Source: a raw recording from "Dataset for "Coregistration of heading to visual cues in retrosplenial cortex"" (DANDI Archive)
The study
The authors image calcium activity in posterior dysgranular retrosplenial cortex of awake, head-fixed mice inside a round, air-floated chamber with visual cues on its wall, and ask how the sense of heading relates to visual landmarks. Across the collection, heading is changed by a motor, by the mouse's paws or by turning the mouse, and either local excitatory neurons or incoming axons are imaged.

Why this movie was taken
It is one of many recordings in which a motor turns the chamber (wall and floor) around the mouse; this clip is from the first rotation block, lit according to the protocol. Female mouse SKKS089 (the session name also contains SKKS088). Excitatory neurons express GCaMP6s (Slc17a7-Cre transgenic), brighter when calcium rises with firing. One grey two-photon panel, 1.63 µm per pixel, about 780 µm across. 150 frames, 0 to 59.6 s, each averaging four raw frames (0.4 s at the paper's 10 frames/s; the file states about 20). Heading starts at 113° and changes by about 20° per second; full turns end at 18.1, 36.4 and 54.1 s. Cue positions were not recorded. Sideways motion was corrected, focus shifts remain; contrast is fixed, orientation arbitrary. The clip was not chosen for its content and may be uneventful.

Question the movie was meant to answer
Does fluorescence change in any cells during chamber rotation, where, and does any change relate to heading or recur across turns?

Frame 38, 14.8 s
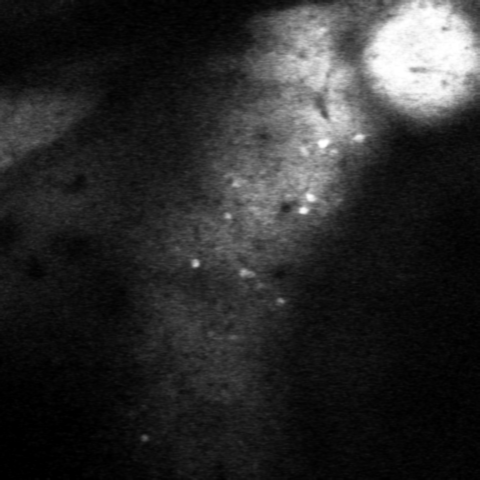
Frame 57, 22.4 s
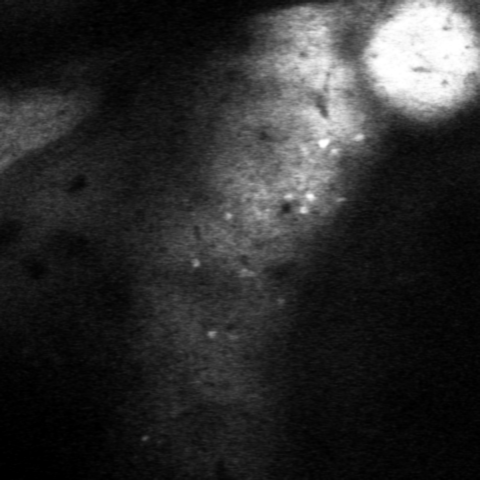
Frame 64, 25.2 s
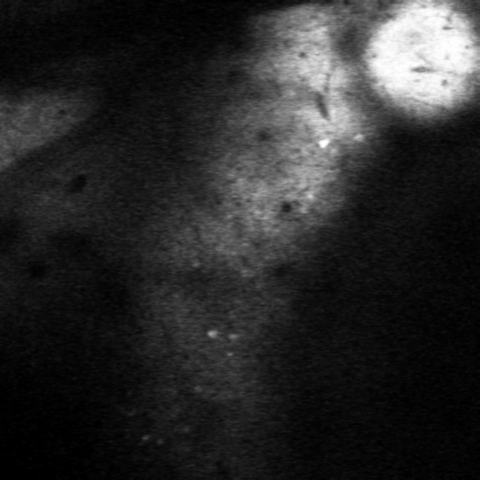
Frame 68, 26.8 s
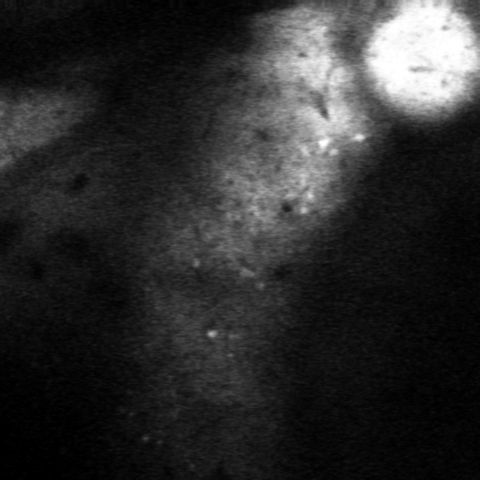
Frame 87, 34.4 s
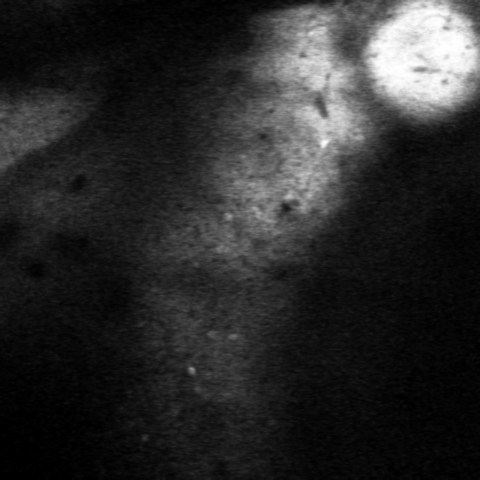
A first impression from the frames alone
One excitatory neuron peaks near the same chamber angle on three consecutive turns. The soma peaks at about 12.4, 30.0 and 48.0 s (about 247°, 238° and 238° into the turns), spacings close to the 18 s turn, while neighbours within about 60 µm do not repeat. The vessels look alike at the peaks and in the dark periods before them. Retrosplenial neurons are known to carry heading and landmark signals, and the head is still here, so a visual cue, floor contact or a repeated movement could drive it. Choosing the best of many cells over three turns can also give a chance match.

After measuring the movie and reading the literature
One neuron brightens at one chamber angle
While a chamber turned around a mouse whose head was held still, 1 of 74 sampled spots in its retrosplenial cortex brightened at nearly the same chamber angle on three turns running, even after an overlapping cell that blurred the third peak was separated out; what drives it is untested.

Retrosplenial neurons carry a sense of direction, and the source paper asks whether that sense works when the room turns and the head does not. The first reader picked one bright cell that seemed to peak at the same chamber angle on three turns. Neither its cause nor its persistence can be tested in this clip: there are no later turns, darkness, reversed rotation or body video.

The repeat is real, but the object was misread. On the third turn the bright spot is not one soma. A second cell, about 6 µm away in the image and silent for the first 44 s, switches on before the expected angle and stays on past the end of the turn. That is less than a soma width, so the two probably sit at different depths (inference). I separated them with fixed Gaussian shapes, with NMF, and with raw pixels on the edge away from the intruder. All three show the original cell rising again on turn 3. Its half-rise falls at 216, 219 and 223 degrees into the turns, within about one frame.

Is it luck? It is the only one of 74 ROIs to pass, and shifting the turns against each other gave a match this good, in any ROI, at 1-2 of 576 alignments. The result is the same with 39 or 132 ROIs. Vessels look alike in and out of the events. Averaging, alignment or the fixed display could not create an 18-s repeat, but the excerpt allows only three turns.

No ROI passed in four other rotating movies or the stationary one. This says little: an added response of ordinary size was found in only 10-36% of ROIs in three-turn movies.

A heading or landmark cell is the likeliest cause, because the opened paper finds 14.2% such neurons under the same motor rotation and describes one in its Fig. 1G caption. A repeated movement or arousal at one angle is a serious rival. Other cells also tended to rise at these three moments (12, 10 and 9 of 72; p 0.04), although rises across the field do not follow chamber angle. Constant speed leaves an 18-s rhythm formally possible. Weaker activity near 40-110 degrees on two turns shows the response is not exclusive.

This is a sound, expected single example of what the paper reports, with one caution: an overlapping cell can enter an ROI on one turn only.

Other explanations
1) A stereotyped movement, arousal or tactile event at one chamber angle (about 23%, raised after). For: 12, 10 and 9 of 72 other ROIs rise at U's onsets; compared like with like (5-frame windows) the mean of 10.3 has p 0.04, although singly 9%, 16% and 22% of windows do as much. A second weak cell repeats at a similar phase. Against: rise counts over the whole field do not repeat with angle (score 0.06, p 0.35), and just one other ROI rises at all three onsets, the chance mean. Untested without body video.
2) Chance best-of-many match over three turns (about 8%). For: chosen by eye, six movies examined, correlated shifts. Against: family-wise p 0.0017-0.0035, unchanged by ROI number.
3) An intrinsic rhythm near 18 s, unrelated to angle (about 3%). The fake-period score peaks at 18 s, but constant rotation cannot exclude it.
4) Mixed ROI, focus, motion or processing artefact (about 1%). The third peak of a whole-blob ROI is inflated by L, but U is seen separately, and vessel texture is stable. Averaging four raw frames (0.4 s) blurs timing to about 8 deg but cannot create an 18-s repeat. Rigid correction leaves residual shifts of 0.25 px or less. A single optical plane has thick enough depth of focus to overlay U and L, which made the misreading. The 60-s excerpt limits the test to three turns and could make a coincidence look like tuning; that is rival 2.

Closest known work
PMC10082791 (opened, the nearest): same preparation and same phenomenon, many more trials, plus darkness and cue changes; this movie belongs to its dataset. Nothing about the tuning is left as new; only the ROI detail (an overlapping cell active on one turn) is not mentioned in the passages I read.
Not opened, abstract openings only: PMC10932540, retrosplenial and thalamic head direction signals nearly synchronous, tetrodes; PMC7438634, stimulus-position and locomotion responses in mouse retrosplenial cortex, relevant to the visual and movement rivals; PMC7064342, landmark-anchored activity in head-fixed mice; PMC6055052, model mentioning bidirectional cells; PMC9770022, rat thalamic head direction cells under rotation; PMC8815790, demixing contaminated calcium traces, the known kind of problem seen on turn 3.

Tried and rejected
Third peak from L alone: rejected (edge pixels and NMF). Focus or drift: rejected. Saturation: 2-4 pixels on turn 2 only. Neuropil or global brightness: weak. Population-wide locking in main: absent. A process at (244,210) correlates with U at only 0.43-0.55, so it was not used as identity proof. My first comparison of co-rising cells in a check set 5-frame maxima against single-frame percentiles; a check replaces it with matched windows.

